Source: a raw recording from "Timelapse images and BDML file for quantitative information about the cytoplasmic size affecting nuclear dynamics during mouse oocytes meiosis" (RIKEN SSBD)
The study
The authors followed mouse oocytes with normal, experimentally halved or experimentally doubled cytoplasm through meiosis I by 3D confocal time-lapse, to test whether and how cytoplasm size matters for the acentrosomal spindle and chromosome alignment. Chromosomes were imaged together with the spindle, microtubule-organising centres (MTOCs) or kinetochores.

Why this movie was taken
It is one of several MTOC recordings of live oocytes listed as having doubled cytoplasm. Magenta: chromosomes (H2B-mCherry). Green: MTOCs (mNeonGreen-Cep192). Label names are inferred from companion recordings. The field is 53 µm wide (0.133 µm per pixel), around the chromosomes and smaller than the cell. There are 86 frames; the interval is not recorded (3 or 5 min in other recordings, so about 255 or 425 min in all, inferred). Time of nuclear envelope breakdown is not recorded. Each frame is a maximum projection of 28 planes 1 µm apart, so depth is lost; contrast is fixed per channel. The spindle is unlabelled and may lie side-on, tilted or end-on. File names indicate that stacks were top-hat filtered and registered, so cytoplasm and overall drift are not shown. Sudden dimming may be loss of focus.

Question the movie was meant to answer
In an oocyte with doubled cytoplasm, how do the MTOCs and chromosomes change in arrangement and position over the recorded part of meiosis I?

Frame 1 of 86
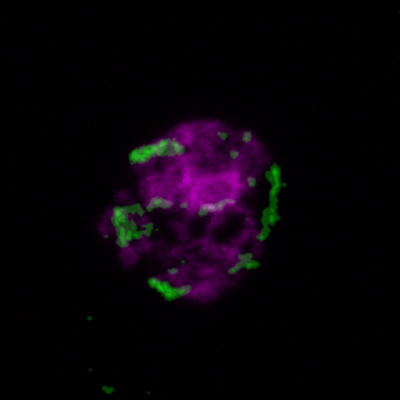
A mouse oocyte has no centrioles, so it builds its meiosis I spindle from many acentriolar MTOCs, whose Cep192 scaffold recruits microtubule nucleators, and from microtubules that form around the chromosomes. In other mouse oocytes, MTOCs loosen and are stretched along the nuclear envelope by dynein near envelope breakdown. Kinesin-5 then helps break them up, and the fragments sort to two poles while the paired homologues (bivalents) align between them. Doubling the cytoplasm probably supplies more MTOC material and microtubule subunits around the same chromosome set, and the recording tests whether sorting and alignment still work.

The oocyte appears to be at, or very close to, nuclear envelope breakdown. H2B still fills a roughly 25 µm rounded territory as diffuse, patchy signal, with no separate condensed bivalents resolved; some of it may be free nucleoplasmic histone. Cep192 forms ribbons and plaques around that territory, one about 10 µm long and following its curve, as expected of MTOCs stretched over a nuclear surface. Those apparently inside probably lie on its upper or lower face, flattened by projection. A few small foci lie away in the cytoplasm. The MTOCs show no two-pole arrangement, so bipolarity has yet to be established. Whether the envelope is still intact cannot be judged without a membrane marker.

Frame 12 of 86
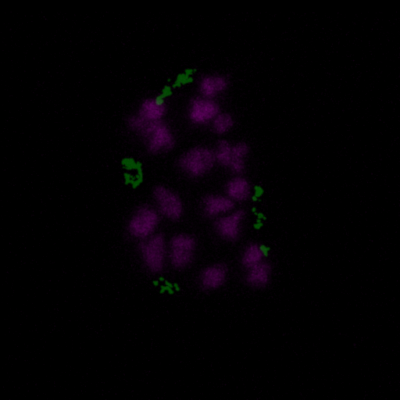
The oocyte has very probably passed envelope breakdown and begun microtubule-driven spindle assembly. Its chromatin first drew in from about 25 µm to 16–17 µm across by frame 5 while the diffuse H2B signal cleared. It then resolved into condensed clumps and, from frame 8, spread quickly into separate bodies, probably mostly individual bivalents, now scattered over roughly 28 × 19 µm. In other mouse oocytes, microtubules growing after breakdown form a ball and carry bivalents outward onto its surface; the same process would explain this spreading, although projection hides whether the centre is empty.

The MTOCs stayed outside the chromosomes and shortened from ribbons into about six compact plaques. Both labels dim strongly from frame 8, so the plaques look like strings of tiny foci here, but a less filtered recording of the same oocyte shows them whole. The post-breakdown fragmentation that kinesin-5 drives in other mouse oocytes (PMC4501430) is therefore not resolved. Cep192 still sits at both ends and both flanks of the elongated group, so poles are not yet sorted, and the bivalents show no alignment.

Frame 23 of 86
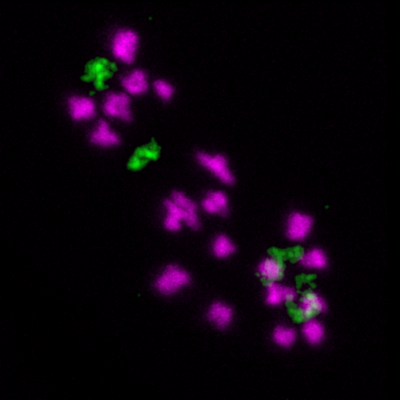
The oocyte is becoming bipolar, but its bivalents are being strung along the growing axis instead of gathering at its middle. The chromosome group lengthened steadily from about 28 to 49 µm. This fits microtubules being slid outward, probably by kinesin-5, although a spindle tilting into the imaging plane could add to the apparent length.

The MTOCs are sorting unevenly, as whole plaques rather than small fragments. Two plaques on one flank merged by about frame 15, and the cluster that had lain at one end joined that flank, forming a loose group about 10 µm across at one pole. At the other side, a terminal cluster and a second one about 12 µm inward have not merged. Both labels brightened again after their dimming, so the apparent gathering of tiny foci is regained signal, not clustering.

About 19–20 chromosome bodies are visible, matching the 20 bivalents of a mouse oocyte, so this is not anaphase. Many surround the polar MTOCs, probably drawn there by dynein or unbalanced kinetochore attachments.

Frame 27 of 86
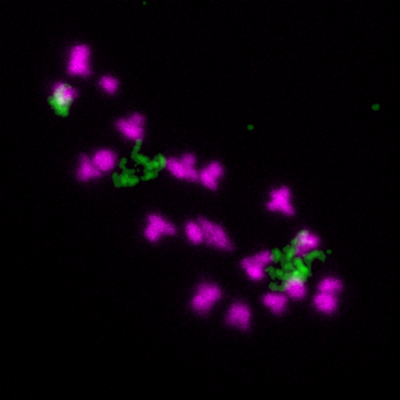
The oocyte is consolidating one pole while the other half of the spindle stays divided between two MTOC sites, so it still works more like a three-pole array than a bipolar one. At the first pole, two separate Cep192 arcs drew together into a single network, shrinking from about 10 to 8 µm, probably through dynein and minus-end crosslinkers. At the opposite side, the terminal cluster tightened, but the inner cluster opened into a dimmer, branched mesh about 7 µm across. This suggests the same scaffold being stretched, perhaps by kinesin-5 or opposing microtubules, although a turning plaque could look similar. The two remain 12–14 µm apart.

Elongation has paused: the outermost MTOCs stay about 38 µm apart while the axis turns by roughly 12°.

The inner cluster probably captures bivalents as an extra pole would. One elongated bivalent closed from about 9 to 6 µm from the cluster's centre and lost its stretched shape. All 20 bodies can be counted, still scattered without a plate.

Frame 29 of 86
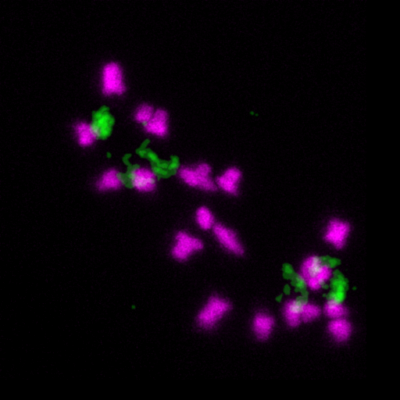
The oocyte is beginning to gather its divided half-spindle into one pole, while the other pole loosens. The inner MTOC mesh and the terminal cluster closed steadily from about 13 to 8 µm, yet the mesh stayed open. Dynein and minus-end crosslinkers probably pull them together. The mesh also lies slightly farther from the first pole (24 to 26 µm), so uniform foreshortening cannot explain the approach, though a turn in depth could contribute.

At that first pole, the compact network parted into a bright outer arc and dimmer inner fragments spanning about 9–10 µm, so its consolidation was not lasting. A bivalent about 5 µm from its centre moved over the MTOCs, consistent with poleward pulling outweighing alignment forces; overlap alone cannot show that it entered the pole.

Between the poles, one bivalent remains stretched roughly along the axis, suggesting tension from both sides. Most others remain scattered, without a plate.

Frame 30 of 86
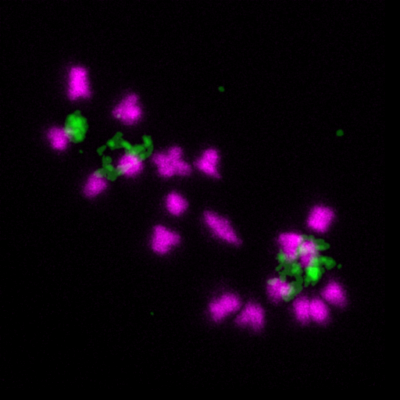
The oocyte is drawing its first pole back together, while merging at the divided side has stalled. At the first pole, the bright outer Cep192 arc rounded into a focus, and its distance from the inner fragments fell from about 5 to 3 µm. This fits dynein and minus-end crosslinkers regaining ground, so last frame's loosening was brief, though tilt may contribute. Opposite, the mesh now forms an open horseshoe around a bivalent and stays about 8 µm from the compact terminal cluster. The whole array turned about 5° without clearly lengthening.

The bivalent I described as moving over the first pole now appears as two bodies at the edge of its network, so projection overlap probably made it look like pole entry.

Bivalents are still pulled in different directions. One moved about 2 µm toward the first pole. The stretched bivalent kept its distance from that pole, while its round neighbour separated from it toward the mesh. Attachments are probably still unequal, and there is no plate.

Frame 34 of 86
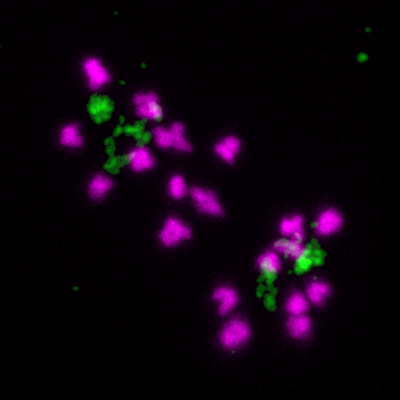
The oocyte is resuming the merger of its divided side while its first pole comes apart again, so neither pole is yet stable. The compact terminal cluster swung around the horseshoe mesh and closed from about 8 to 6 µm, mostly after frame 31. It accounts for most of a small fall in the outermost MTOC separation, from 37 to 34 µm, so the spindle need not be shrinking. Dynein and minus-end crosslinkers probably draw the two together, yet one arm of the horseshoe broke away and came to overlie a neighbouring bivalent.

At the first pole, the bright cluster tightened, but a dimmer strand separated to 6–7 µm inward, with bivalents between. Opposite changes at the two sides argue against simple tilt, and suggest that outward sliding, perhaps by kinesin-5, still competes with clustering.

The stretched bivalent moved about 3 µm toward the divided side, mostly between frames 32 and 33, and became stubbier, suggesting its balance of pulls shifted. The others remain scattered without a plate.

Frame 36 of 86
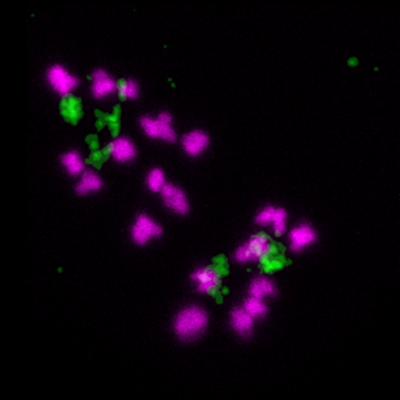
The oocyte keeps the reach of its array, but neither pole finishes consolidating. The outermost MTOCs stay 33–34 µm apart on an unchanged axis, suggesting that outward and inward forces are nearly balanced. At the divided side, the merger stalls with the terminal cluster 5–6 µm from the mesh, which parts into two pieces. At the first pole, the bright cluster briefly opens, then takes in fragments beside it, while the dimmer strand stays 6–7.5 µm away.

That strand and a C-shaped bivalent approach each other, from about 5.5 µm to overlap, while a bivalent that overlay the strand separates toward the bright cluster. Bivalents are probably still exchanging attachments between MTOC sites, though overlap could be in projection only.

One body beside the mesh resolves into two, giving 20 in all, so this is probably two overlapping bivalents separating rather than homologues splitting. Four bivalents hold within about 3 µm of the midplane, perhaps under balanced pulls; most remain near the MTOCs, so there is no full plate.

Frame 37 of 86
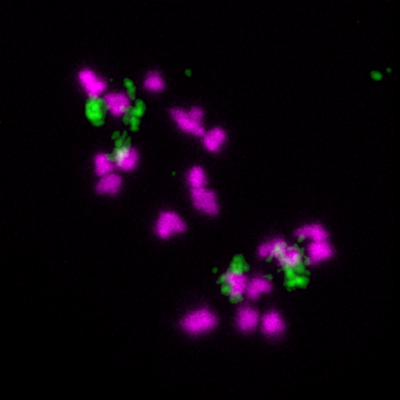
The oocyte still holds its two-sided array without completing either pole; most of the change is local, where bivalents and MTOC fragments reposition around each other. After discounting a shift of about 3 µm shared by the whole array, the outermost MTOCs remain about 34 µm apart on nearly the same axis.

At the first pole, the dimmer strand stays about 8 µm from the bright cluster and opens around the C-shaped bivalent, with Cep192 foci now on both sides of it. A neighbouring bivalent also closes on the strand, so it probably still nucleates and anchors microtubules as a pole of its own.

At the divided side, one bivalent moves 2–3 µm to lie between the terminal cluster and the mesh, which stay about 5 µm apart. Another leaves its MTOC fragment (about 1 to 3 µm), while a third comes to overlie the lower mesh piece. This probably reflects changing attachments, though turning in depth could contribute. The same four bivalents remain near the midplane, and there is still no full plate.

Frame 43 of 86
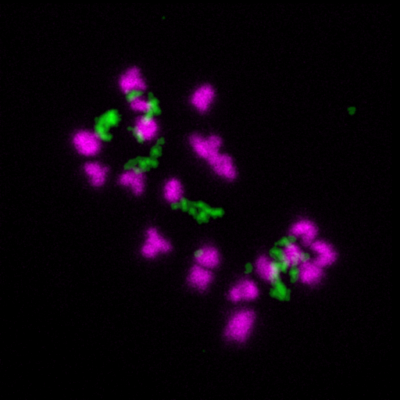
The oocyte tidies its first pole by losing an MTOC rather than merging it, sending unsorted material into the spindle middle. The dimmer Cep192 strand stayed about 8 µm from the bright cluster until frame 40, then steadily retreated to about 14 µm, ending near the midplane as a 7 µm ribbon. Motors acting on microtubules from the divided side probably pulled it across, though outward pushing by kinesin-5 would look similar. It left the C-shaped bivalent behind with a small Cep192 focus, which weakens my earlier view that the strand firmly anchored bivalents.

At the divided side, the terminal cluster and mesh pieces remain unmerged, 6–7 µm apart. The outermost MTOCs drew in from about 34 to 30–32 µm.

Alignment briefly improved: five bivalents formed a loose row across the midplane by frame 41, a partial plate. One has since moved toward the divided side, and another now touches the ribbon's end. All 20 bodies remain countable, most of them unaligned.

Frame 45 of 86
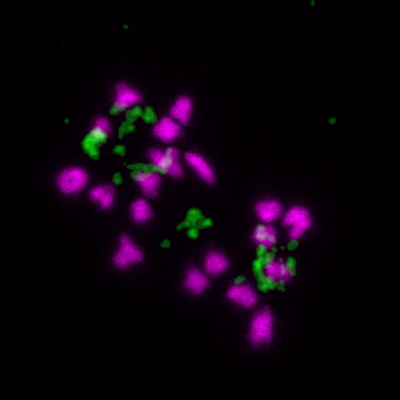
The oocyte draws its first pole into a ring while its divided side spreads out. At the first pole, the bright cluster and the pieces beside it now form one open Cep192 ring, about 6 µm across, around a bivalent. Dynein and minus-end crosslinkers have probably gained ground there, though a turning array could close the gaps in projection. At the divided side, the terminal cluster stays compact but the mesh breaks into scattered foci, and one strand thins into a thread reaching over a bivalent, as if pulled from the midplane.

The midplane ribbon rounds from 7 to about 5 µm and begins to drift back toward the first pole, which it had just left, from about 13.5 to 11 µm from that pole's cluster. It stays about 17 µm from the divided side's terminal cluster. The bivalent touching its end withdrew steadily, so that contact was weak.

Two neighbouring bivalents at the divided side separated, one reaching the terminal cluster while the other moved from about 5 to 10 µm away. Near the midplane, another became elongated nearly along the axis, suggesting tension from both sides. Bivalents thus still respond individually, with no plate.

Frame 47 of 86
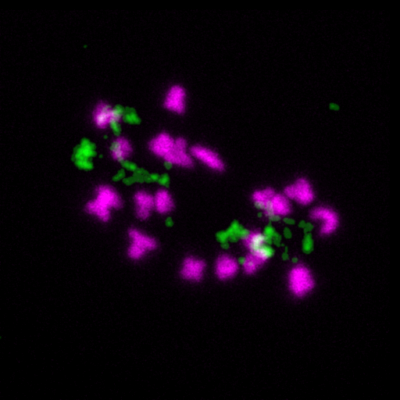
The oocyte is taking its stray MTOC back: the ribbon that strayed into the spindle middle returns to the first pole, the side it came from. It moves steadily from about 17 to 22 µm from the divided side's terminal cluster and closes on the nearest first-pole Cep192 arc from roughly 11 to 5 µm. The outermost MTOCs remain 31–32 µm apart as their axis turns about 10°, so the ribbon moves within the array. Dynein probably carries it toward minus ends, as if its microtubule links to that pole were never fully lost, though turning in depth could contribute.

The receiving pole does not hold its ring. One side compacts into a bright arc over a bivalent while the other strings into separate foci about 6 µm away, so last frame's closure was temporary.

At the divided side, the inner thread becomes a 7 µm beaded strand, and the bivalent that had reached the terminal cluster withdraws from about 2.5 to 5 µm. The elongated bivalent turns with the axis, consistent with continued two-sided tension. One body beside the first pole resolves into two, preserving 20, so this is probably overlap ending. There is still no plate.

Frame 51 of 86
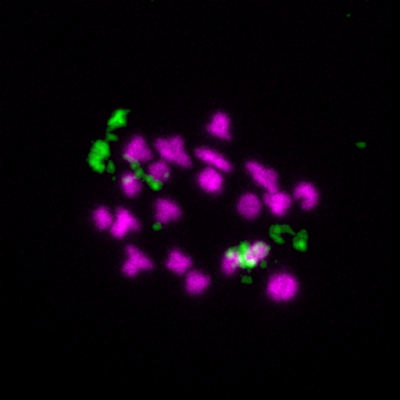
The oocyte takes its stray MTOC back into the first pole, and more bivalents move toward the spindle middle. The ribbon closes the last 5 µm to the bright arc of that pole, touching it by frame 49 and then compacting with it into one 6 µm cluster overlying two bivalents. Its excursion to the midplane and back ends at the side where it began, which fits the minus-end-directed return I suggested. That side still is not one pole: the outer foci join into a separate hooked strand about 6 µm away.

At the divided side, the upper and terminal clusters draw from about 7.5 to 5.5 µm apart, now bridged by small foci. The bivalent that overlay the upper cluster slips inward to about 5 µm from it, probably as its attachments or chromokinesins overcome poleward pull.

A round bivalent moves from about 10 to 15 µm from the terminal cluster, helping form a loose row of five or six across the midplane. This is partial alignment, and the row at frame 41 did not last. The outermost MTOCs draw in from 32 to 29 µm, though tilt could contribute.

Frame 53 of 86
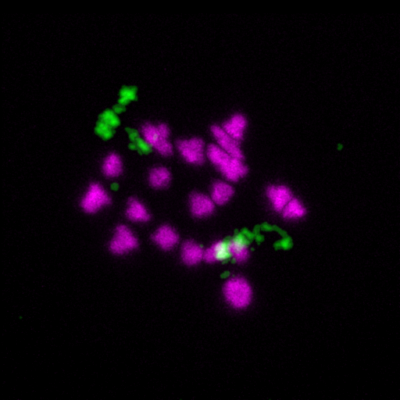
The oocyte is aligning more of its bivalents while both poles remain elongated MTOC chains. About eight bodies now lie within 3.5 µm of the midplane, up from five or six, the broadest partial plate so far. A stretched bivalent moved in from about 6 µm on the first pole's side and now lies beside another, both nearly parallel to the spindle axis, as balanced pulls from the two sides would produce. The array turned about 10° with its outermost MTOCs still 28–29 µm apart, so rotation in depth may exaggerate the gathering.

At the first pole, foci spread from the compact cluster toward the hooked strand, linking them into one Cep192 chain about 10 µm long. Minus-end crosslinkers probably connect the two sites, although they have not collapsed to a point. At the divided side, the inner beaded strand shortens to about 4 µm and draws nearer the terminal cluster, from 6.5 to 5 µm.

Several bivalents still lie near or beyond the MTOCs, so alignment is incomplete.

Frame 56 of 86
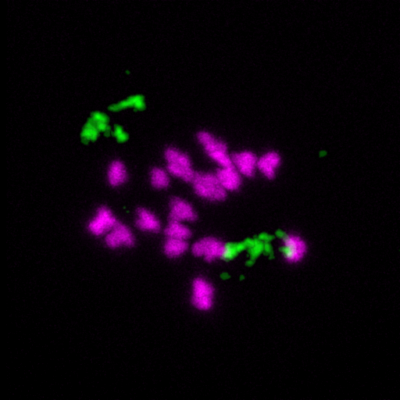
The oocyte is moving bivalents inward from both sides, and those near the midplane now form a more compact group, although both poles keep reorganising. At the divided side, the bivalent beside the inner Cep192 strand moved steadily from about 7 to 12 µm from the terminal cluster. At the first pole, two bivalents slid out from under the Cep192 mesh toward the middle while the mesh shifted slightly outward. Stronger chromokinesin pushing or more balanced kinetochore attachments could explain this. About nine bodies lie within 3.5 µm of the midplane, and overlap now hides some of the 20.

Alignment is not uniform. A close pair at the first pole's side parted from about 2.5 to 9 µm by frame 54, one joining the central group and the other moving over that pole's outermost MTOC, so two bivalents probably responded to different pulls.

The first pole's 10 µm MTOC chain did not hold: its mesh thickened, but the terminal fragment separated and dwindled. At the divided side, the inner strand drew in from 5 to 3.5 µm while the upper cluster detached.

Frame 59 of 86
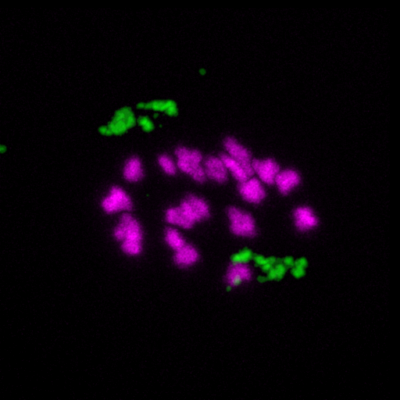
The oocyte is bringing in its outlying bivalents, as a spindle with two working sides should. The clearest case starts alone, about 12 µm to the first pole's side of the midplane. It moves in steadily and joins a pair on the spindle's flank, roughly level with the midplane, probably after gaining attachments or pushing that offset its poleward pull. From frame 57, the bivalent overlying the first pole's terminal MTOC also leaves it, ending about 7 µm away.

Gains are offset elsewhere: one body leaves the central group toward the first pole, and the bivalent at the mesh's inner end moves poleward. About nine bodies still lie within 3.5 µm of the midplane. Two elongated ones lie side by side nearly along the axis, consistent with two-sided tension. Many bivalents outline an oval, possibly a tilted belt around the spindle.

The first pole's terminal fragment has rejoined its mesh as a nearly continuous 10 µm chain, while the divided side keeps three separate clusters. Both poles therefore remain broad, with outermost MTOCs about 32 µm apart.

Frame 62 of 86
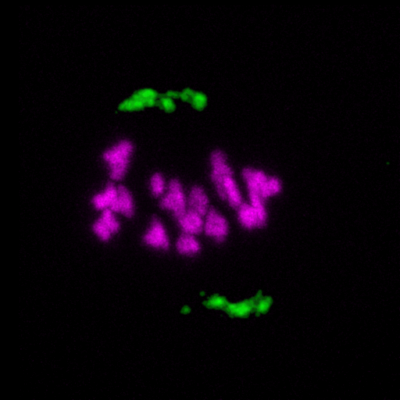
The oocyte now comes close to a working bipolar spindle: its visible MTOCs form two facing chains, and every bivalent lies between them. The last bivalent over the first pole's chain moved steadily inward, from about 2.5 to 8 µm from the nearest Cep192 cluster. The outlying flank bivalent elongated roughly along the axis and joined its neighbours. Along the axis, the chromosome group shortened from about 20 to 14 µm, with most bodies within 5 µm of the midplane. Several are now stretched nearly poleward, suggesting that more homologue pairs are attached to both sides. The array turned by about 20°, so a more side-on view may exaggerate this gathering.

At the divided side, the small cluster joined its larger neighbour by frame 60, and the upper one was bridged to them by frame 62, making an 11 µm chain, so this side finally acts as one pole. Minus-end crosslinkers probably link these clusters without focusing them to a point, giving broad poles.

Alignment remains incomplete: one bivalent group stays about 9 µm toward the divided side.

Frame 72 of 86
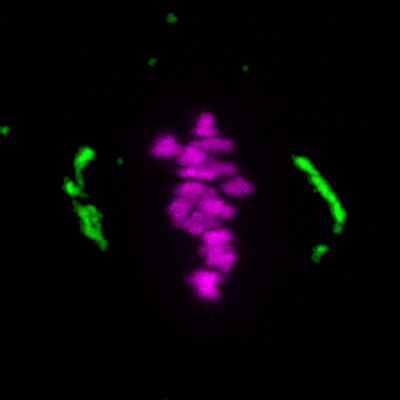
The oocyte reaches a loose metaphase-like arrangement: a bipolar spindle with its bivalents in a ragged plate midway between the poles. The group left nearer the divided side moved inward by frame 64. By frame 69 the chromosome band had narrowed to about 9 µm along the axis but stayed about 25 µm wide. Several bivalents are stretched nearly poleward, as expected when homologues are pulled from opposite sides. No two chromosome sets separate, so this is not anaphase. By frame 72 two bodies sit 4–5 µm off the midplane on opposite sides, so alignment is still imperfect.

Both MTOC chains lengthen to about 12–14 µm, curving around the spindle ends about 31 µm apart, so the poles remain broad. The polar Cep192 clusters of a control oocyte from this study span only about 6–9 µm, so extra MTOC material or a larger spindle may keep these open. A fragment parts from the first pole's chain by frame 72.

The array turns about 70°, mostly after frame 64 and by about 25° in the last interval. A faint cytoplasmic focus about 27 µm from the plate moves only about 2 µm while the axis turns 35° (frames 69–72), so the spindle rotates within the cytoplasm, perhaps driven by actin, rather than the whole oocyte rolling.

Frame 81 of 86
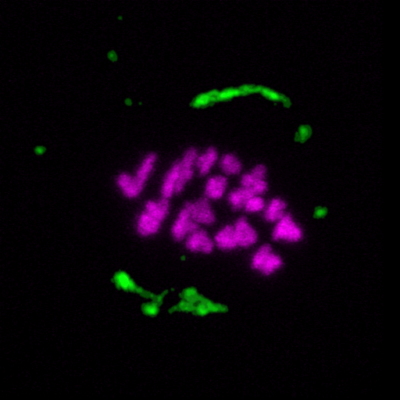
The oocyte keeps its bivalents loosely aligned as its spindle swings another 70° or so. The two off-midplane bodies rejoin the band by about frame 75, suggesting the plate still corrects errors. From frame 78 the band opens into roughly 20 distinguishable bodies, spreading from about 10 to 13 µm along the axis while staying about 24 µm wide. The Cep192 chains also appear slightly closer, at about 28 µm. A tilted plate would produce both, so this is probably not loss of alignment. Nor is it anaphase, because homologues have not become two sets. Several bivalents remain stretched toward the poles.

The faint cytoplasmic foci shift around the spindle far less than its poles do, supporting rotation within the cytoplasm.

The first pole's chain is now a nearly continuous 13 µm arc, although its fragment stays 4–5 µm away and another focus sits at the plate's flank. The divided side remains broken into clusters linked partly by a thread. Neither pole focuses to a point.

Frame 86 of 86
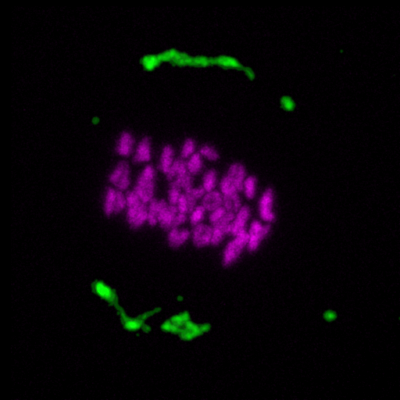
The oocyte enters anaphase I in the last interval: homologues are starting to part. From frame 82 the spindle lies steadier, turning only about 10° overall, and its bivalents remain in a ragged band. At frame 85 about 20 bodies, some overlapping, are still visible, with one bivalent off the band toward the divided side. One frame later they have become well over 20, probably more than 30, smaller and dimmer bodies. The chromosome mass lengthens by 2–3 µm along the axis and narrows from about 24 to 22 µm. In other oocytes, APC/C frees separase to cleave arm cohesin, and the pulled homologues come apart together, which fits this suddenness.

The MTOC chains also move from about 31 to 34 µm apart, probably early anaphase elongation. Neither pole ever focused to a point.

No gap yet divides two sets, so accurate segregation cannot be judged. Starting with imperfect alignment fits the weaker spindle checkpoint reported when cytoplasm is enlarged (reviewed in PMC12800424), but one cell cannot show it.

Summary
A mouse oocyte without centrioles builds its meiosis I spindle by sorting several Cep192-marked MTOCs to two sides, while unlabelled microtubules probably position its 20 bivalents. The interval is unrecorded, so times assume 3 or 5 min per frame. At frame 1, Cep192 ribbons lined a 25 µm chromatin territory. By frame 12 (33 or 55 min), the ribbons had shortened to about six plaques and the bivalents had separated; the plaques look broken only because both labels dim. By frame 23 (66 or 110 min), the array was about 49 µm long, with bivalents scattered along it and around the MTOCs. Through frame 51, MTOC clusters repeatedly merged and split, probably as dynein-driven clustering competed with kinesin-5-driven sliding. One MTOC left the first pole, reached the midplane by frame 43 and returned to the same pole by frame 49. Bivalents then moved inward. Two facing MTOC chains enclosed them all by frame 62 (183 or 305 min), and a ragged plate had formed by frame 69 (204 or 340 min). The spindle then swung round, and homologues began parting at frame 86 (255 or 425 min).

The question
The movie answers this partly. The arrangement is clear for this oocyte. MTOCs went from ribbons around the chromatin (frame 1) to a few plaques (frame 12), unstable clusters on two sides (frames 23–51), then two broad chains that never focused to points (frames 62–86). Bivalents went from scattered, many near the MTOCs (frames 23–47), through brief partial rows (frames 41 and 51), to a loose plate (frames 62–85) and the start of separation (frame 86). Another deposited recording of the same oocyte shows two separated sets one time point later, confirming anaphase. In the one electrofusion control I compared, polar Cep192 clusters span about 6–9 µm, against 12–14 µm here. Projection and spindle tilt blur distances and alignment. With one oocyte per comparison, no spindle label and no recorded interval, this does not show that doubled cytoplasm caused the broad poles, slow sorting or imperfect plate.

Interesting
1. An MTOC made a round trip from the first pole to the spindle middle and back (frames 40–49). It may have stayed linked to its pole by microtubules, with dynein pulling it back toward minus ends. I am sure of the return and unsure of the motor. Imaging Cep192 with microtubules in 3D, while acutely inhibiting dynein or kinesin-5, would test it.

2. The spindle turned about 140° between frames 62 and 81, while cytoplasmic foci moved much less. It may rotate within the cytoplasm, perhaps through actin or the cytoplasmic MTOCs. I am fairly sure of the rotation; the driver is a guess. Tracking cytoplasmic particles and the cortex in unregistered stacks, with actin inhibited or the foci ablated, would test it.

3. Homologues began parting at frame 86, one frame after a bivalent lay off the band. A weak checkpoint could allow this, but tilt could mimic misalignment. I have low to moderate confidence. Kinetochore tracking with Mad2 and securin reporters, compared across oocyte sizes and followed to the end of anaphase, would test it.

